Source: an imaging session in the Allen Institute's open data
# Inhibition changes hands in the visual cortex of a mouse that has stopped answering

This mouse was supposed to lick whenever a picture changed. She answered none of 348 changes in time, and after the first five minutes she hardly licked at all. Her behavioural record for the rest of the hour is nearly blank.

The inhibitory neurons of her primary visual cortex were far from idle. They swung between two states. In the high state most of them were strongly active, and each picture raised one smooth wave of activity. In the low state most fell quiet, and pictures often set the circuit ringing at about four beats a second. About one cell in six went against the rest. These cells, commonest near the surface, grew more active as the ringing deepened, until they were as active as at the top of the high state. The low state therefore still had busy inhibitory cells, but different ones.

## The circuit and the experiment

Cortical inhibition comes from several families of neurons. Parvalbumin cells restrain the cell bodies of excitatory neurons, and somatostatin cells restrain their dendrites. VIP cells mainly inhibit other inhibitory cells. Lamp5 cells, which include the neurogliaform cells of layer 1, spread slow inhibition across the uppermost dendrites. These families respond differently to vision, and even subtypes within a family respond differently to arousal (Bugeon et al., 2022).

In this five-month-old female, the calcium indicator jGCaMP8s was targeted to all inhibitory neurons, with no label to tell the families apart. A two-photon microscope followed 482 of them about eleven times a second. They lay at eight depths from 44 to 321 µm, in a column 400 µm wide that spans layer 1 and layers 2/3. Activity is given as ΔF/F, the percentage by which a cell's fluorescence exceeds its baseline, and differences are given in percentage points.

After five minutes of grey screen, a photograph appeared for a quarter of a second every three quarters of a second, for an hour. It repeated several times and then changed to another of eight. About 4% of flashes were left out. The pictures were the protocol's second set, normally introduced after training, and how well she knew them is not recorded. Five more minutes of grey screen and ten showings of a 30-second film followed. The mouse received five free rewards at the start and earned none. She made only seven licks in the last 55 minutes, and the records do not say why.

The running wheel gave no signal, and no pupil measurement was available. The states below are defined by the neurons alone, and any link to running or drowsiness is an inference.

## 1. The population switches on in seconds and fades over a minute

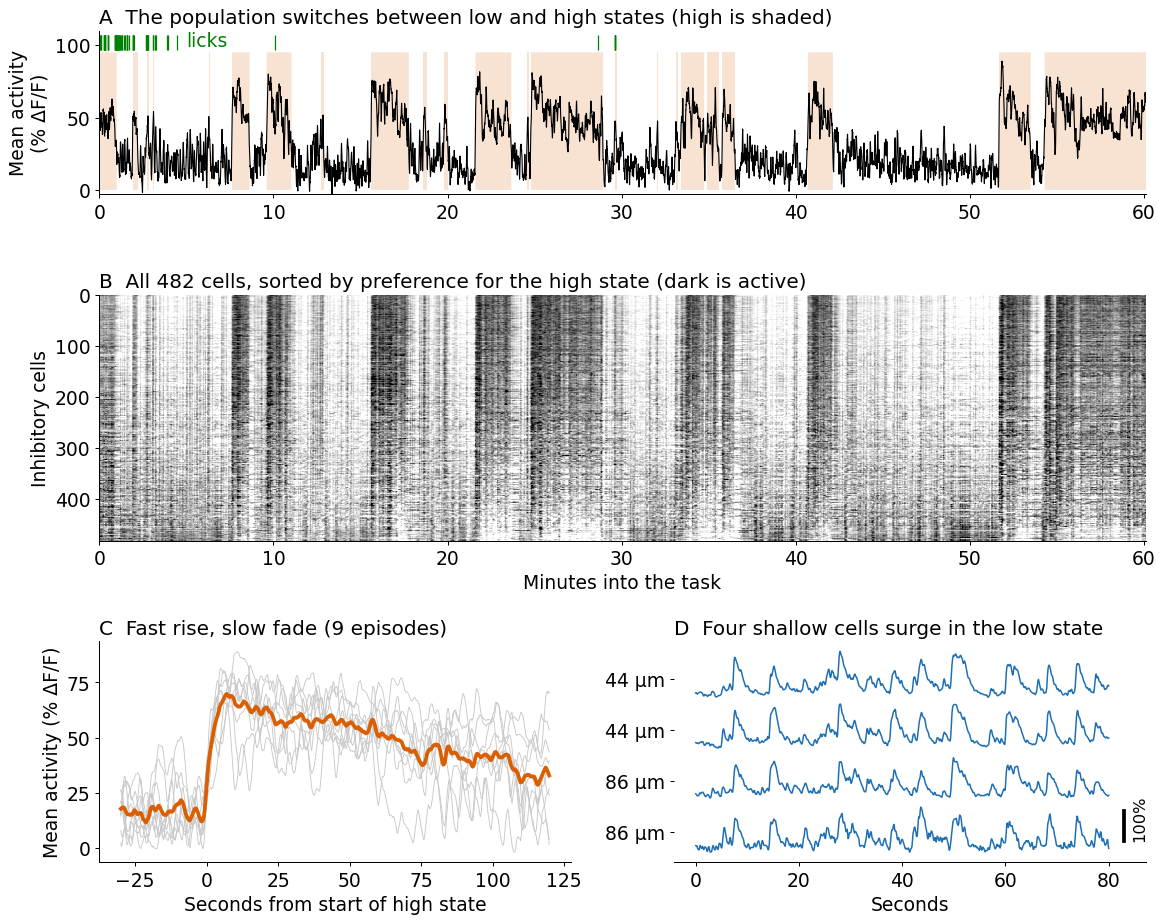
Mean activity gathered around two levels, 18% in the low state and 51% in the high state, which filled 42% of the hour (panels A and B). That step is about eight times the average response to a repeated picture. One shared fluctuation accounted for 41% of all second-to-second variation in the cells' activity.

Of the 482 cells, 402 (83%) were reliably more active in the high state and 34 (7%) were less active. The median cell gained 26 points, and one in twenty gained about 100 or more. The whole column moved together, and leaving out any pair of depths changed the state assignment only 1 to 2% of the time.

After the opening minute there were nine long high episodes. Eight lasted between one and four minutes, and the ninth ran on for 13 minutes, into the film. They were lopsided in time (panel C). The main part of the rise took a median of 4 seconds, whereas the slide from near the peak back to the low state took a median of 49 seconds, sometimes ending abruptly. The task did not appear to trigger them. Two of the nine began within two seconds of a picture change, as chance predicts, and none began near a lick.

Optical accidents explain this poorly, although brief movements of the brain were not measured. The focus differed by at most 1.5 µm between the start and end of the session, and uncorrected fluorescence showed the same states. Cell bodies brightened more than the surrounding mesh of fine processes, called neuropil (17% against 12%), while 21 cells dimmed outright.

The likely cause is arousal, quite possibly with running. Locomotion is known to raise the activity of VIP, somatostatin and parvalbumin cells alike during visual stimulation (Pakan et al., 2016). A burst of acetylcholine or noradrenaline release that then subsides would fit the shape of the episodes. Whatever roused the cortex, it did not bring the mouse back to the task.

## 2. Brief surges interrupt the low state every few seconds

Four cells at 44 and 86 µm, in or near layer 1, rose and fell almost as one during the low state (panel D above). They lay 80 to 300 µm apart, yet their pairwise correlations were 0.82 to 0.92, against about 0.2 for a typical pair. Correlations of 0.54 to 0.80 remained after discounting the neuropil around each. These four were singled out for their synchrony, so they represent the extreme of the population.

They surged 270 times in the low state, with a median interval of 6 seconds. A surge rose in about a quarter of a second and lost half its height in about 1.6 seconds. More than nine in ten of the other cells joined in, but with a fifth of the amplitude, 12 points against 57. Surges followed picture changes no more often than chance (16% against 15%).

The few licks do not settle what surges are. The four cells were up by 21 points on average just before a licking bout, but they rose before fewer than half of the bouts that did not follow a picture change.

A reasonable guess is that surges are small arousals accompanying fidgets or whisker movements. Layer 1 receives dense long-range and neuromodulatory input, and a few cells there may follow one such input especially faithfully.

## 3. In the low state, pictures often set the circuit ringing

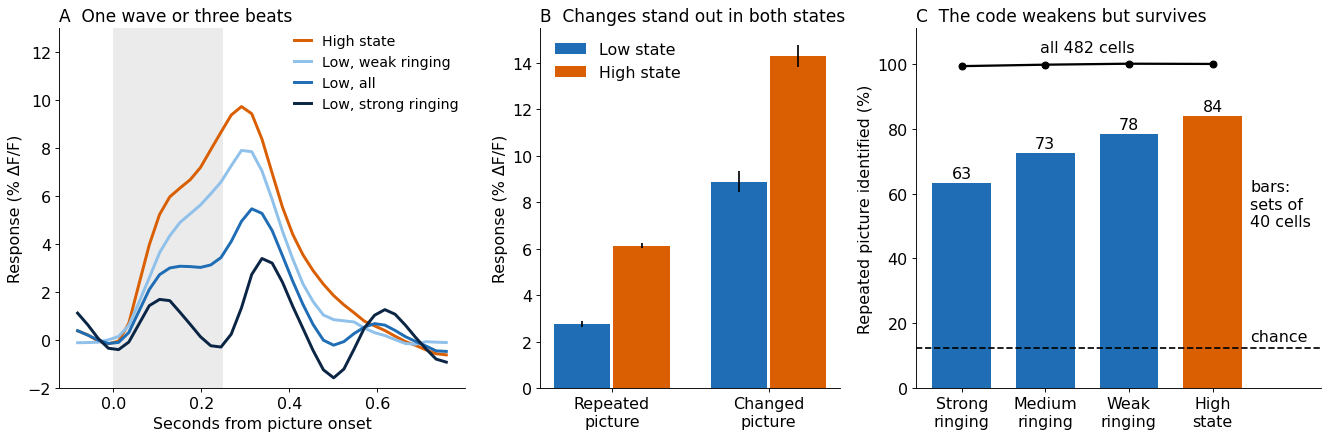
Responses began about 50 milliseconds after a picture appeared, in either state. In the high state they formed a single wave peaking at 0.3 seconds. In the low state the average response broke into three beats, near 0.14, 0.31 and 0.59 seconds (panel A). The first two could be responses to the picture's arrival and departure. The third came a third of a second after the screen had gone grey, and its size depended on the picture. A clear third beat followed about one low-state flash in four, and where ringing was weakest the response was still a single wave.

This ringing showed in both cell bodies and neuropil. Even apart from the average response, the cell bodies' shared fluctuations at 3 to 5 Hz had three times more power in the low state than in the high. Ringing built up gradually after a high episode ended. Its amplitude in the neuropil grew from 1.4% in the first 20 seconds to 2.1% by the end of the first minute. Each brief surge knocked it down momentarily to 1.2%.

The code for the picture weakened as the circuit rang, but it survived (panel C). During a single repeated flash, the activity of all the cells identified which of the eight pictures was showing at least 99% of the time, even with strong ringing, tested on withheld stretches of the session. Chance is 12.5%. The loss showed in random sets of 40 cells, which scored 84% in the high state and 78%, 73% and 63% with weak, medium and strong ringing. This gap between states held throughout the hour and survived discounting the neuropil.

Much of that pattern carried over from earlier repeats, at least partly because calcium signals fade slowly. The whole population's fresh rise to one flash was a poorer guide, identifying the picture 90% of the time in the high state and 58% with strong ringing. Two things worsened together in the low state. The response to a repeat shrank from 6.3 to 2.9 points, and the correlation between cells' flash-to-flash fluctuations rose from 0.08 to 0.20.

The ringing resembles a known 3 to 5 Hz rhythm of mouse visual cortex, which reduces visual responsiveness (Einstein et al., 2017) and is tied to the visual thalamus (Nestvogel and McCormick, 2022). Familiar stimuli evoke a similar rhythm (Gao et al., 2021). A loop between thalamus and cortex that rebounds after each volley is the probable mechanism, though Einstein and colleagues found their rhythm at both high and low arousal.

The evidence here stops short of a self-sustaining oscillation. When a picture was omitted, no reliable fourth beat appeared. A quarter-second flash also has its two edges exactly one 4 Hz cycle apart, so the stimulus may set the tempo. The data support a quickly damped echo that each flash renews.

## 4. The cells register changes that the mouse ignores

After licking had all but ceased, a changed picture still evoked 2.5 times the response to the same picture repeated, 10.8 points against 4.3. The enhancement was reliable in 443 cells (92%) and was found at every depth. Trials on which a change was due but the picture stayed the same gave an ordinary response of 3.9 points.

State and change had roughly additive effects (panel B above). A change added about 6 points in the low state and 8 in the high state. A change in the low state thus raised activity more than a repeat in the high state. That fresh rise alone identified the new picture 91% of the time in the low state and 97% in the high. The mouse's failure to answer cannot be blamed on a lack of visual signal in these cells.

That signal was dense. Compared with moments when the flash was left out, a repeated picture excited 63% of cells and suppressed 15%. About half of all cells responded reliably to all eight pictures. On a sparseness scale from 0 (equal responses to all pictures) to 1 (a response to only one), the median cell scored 0.17. Cells nonetheless had dependable preferences, and the median cell ran 16 points higher during repeats of its best picture than of its worst.

The probable explanation is that inhibitory cells pool many excitatory inputs, which adapt as a picture repeats. A new picture recruits fresh inputs. This requires neither reward nor a decision to act.

## 5. A minority of cells is active at both extremes of state

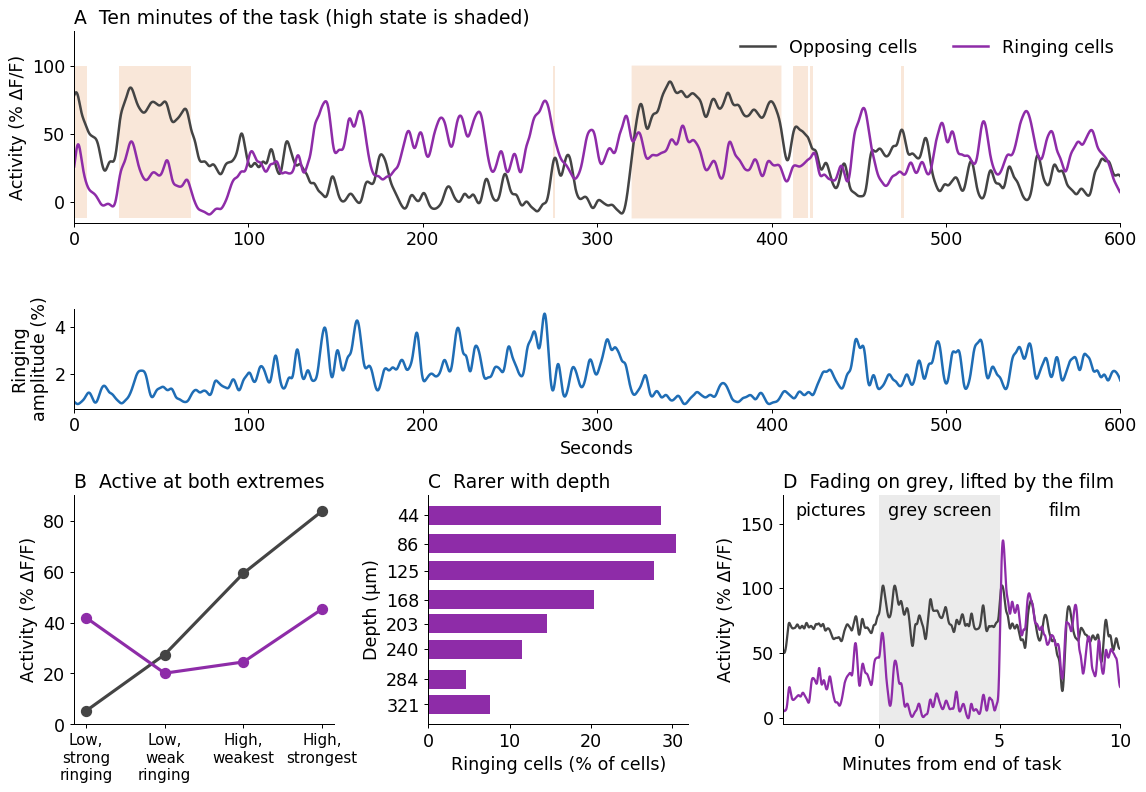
Within the low state, 86 cells (18%) followed the strength of the ringing, with correlations above 0.3. I call them ringing cells. Another 188 (39%) did the reverse just as strongly, and I call them opposing cells. The rest lay between, so these are the ends of a continuum. Each cell's position on it was very stable, correlating at 0.97 between alternating two-minute stretches. It did not depend on which picture was showing or on slow drift.

The two groups traded places repeatedly (panel A). In stretches not used to choose them, opposing cells climbed steadily across four conditions, from strong ringing through weak ringing to the weakest and strongest parts of the high state. Their activity was about 4%, 27%, 58% and 85%. Ringing cells traced a U across the same conditions, at about 44%, 21%, 24% and 46% (panel B). The groups therefore moved against each other in the low state (correlation −0.5) and with each other in the high state (+0.4).

A simple comparison of high and low states would miss these cells. They averaged about 31% in both and would seem indifferent to state.

Neuropil did not create the U. With strong ringing, the uncorrected fluorescence of ringing cells rose by about 9% while their surroundings stayed level. The negative correlation between the groups is less secure in size. It was only −0.1 in uncorrected fluorescence, where both groups share a background signal.

Ringing cells made up 30% of cells at the two shallowest depths and 5% at the two deepest (panel C). They did not form a patch across the cortical surface. Vision also drove them (panel D). They fell from 27% in the last five minutes of pictures to 12% on the final grey screen, spent in the high state, while opposing cells ran at 77%. They flared during its first minute, however, so they could be active with nothing to see. The film lifted 81 of the 86, bringing the group to 65%, while opposing cells slipped to 64%. Yet a cell's link to ringing was unrelated to the size of its ordinary flash response.

Ringing did not reliably foretell the switch to the high state. It swelled just before some episodes, but across all nine the preceding ten seconds were unremarkable for the low state.

Other work suggests who these cells might be. Certain parvalbumin, somatostatin and Lamp5 subtypes fire most in resting, oscillating cortex, and such subtypes express more inhibitory receptors for acetylcholine (Bugeon et al., 2022). That study found activity in intermediate arousal to lie generally between the extremes, which makes the U unexpected. Layer 1 holds few parvalbumin or somatostatin cell bodies, so Lamp5 cells are good candidates for the shallowest ringing cells. About six in ten lay at 125 µm or deeper, where other families are also plausible.

My guess is that these cells follow strong excitatory input from any source. Synchronous volleys would supply it during ringing, and amplified visual responses would supply it in the high state. Between the two they would have neither.

## 6. A missing picture lifts many shallow cells and lowers most deep ones

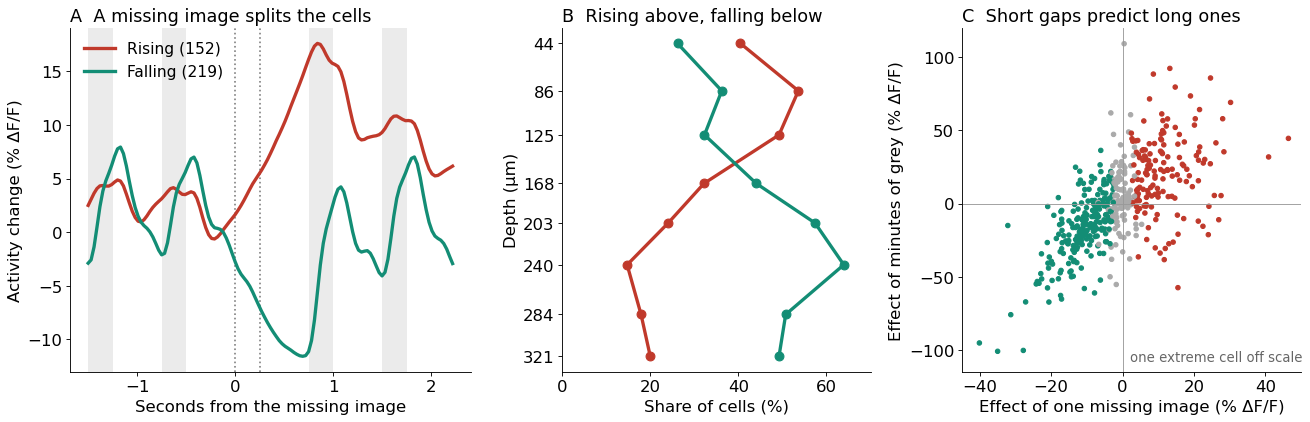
When a flash was omitted, 152 cells (32%) rose and 219 (45%) fell (panel A). Depth shifted the balance (panel B). At 125 µm and shallower, 49% of cells rose and 32% fell. At 203 µm and deeper, 19% rose and 55% fell. The neuropil around rising cells dimmed slightly, so their signal was their own.

Rising cells were also the ones most lifted by the high state, with a median gain of 57 points against 16 for falling cells. Their omission response persisted in both states, reaching 15 points in the high and 10 in the low. Ringing cells mostly belonged to the other side, with 62 of the 86 falling and only 9 rising.

Such ramps are a known property of VIP cells viewing familiar pictures in this task (Garrett et al., 2020), and many rising cells are probably VIP cells. Here the ramps occurred in a mouse that was earning nothing, so they do not require active performance.

Two observations suggest that they need not signal surprise either. First, the climb began about 0.2 seconds before the picture was due and passed through that moment without a step, as spiking does in other recordings of this task (Nitzan and Buzsáki, 2025). Second, a cell's response to one missing flash predicted its activity during minutes of grey screen, when no flash was imminent (rank correlation 0.66, panel C). Compared with the last minutes of the task, also in the high state, 80% of rising cells were more active on the grey screen, against 19% of falling cells. Among rising cells alone, however, the size of the ramp predicted little (0.15).

The simplest mechanism is release from suppression. Rising cells began to climb before ordinary flashes too, and the picture cut the climb short. They gained about 2 points when it appeared, against 5 to 6 over the same interval when it did not. Visually driven interneurons probably hold them down, and any pause lets them drift towards the level set by arousal. Mutual inhibition between somatostatin and VIP cells, which prefer high and low contrast respectively (Millman et al., 2020), could do this. A contribution from learned timing remains possible.

## What this session adds

In this one mouse, an hour of uniform non-response contained a repeating cycle. Most inhibitory cells switched on within seconds and faded over a minute or more. Ringing then built up and a minority of cells, commonest near the surface, became active. Small groups of cells told repeated pictures apart less well, but the whole population still identified them, and changes came through clearly. Those are measurements. That the cycle reflects arousal, and that the ringing involves the thalamus, are inferences from other work. The identities of the cells remain guesses, which molecular labelling of these same neurons could test.

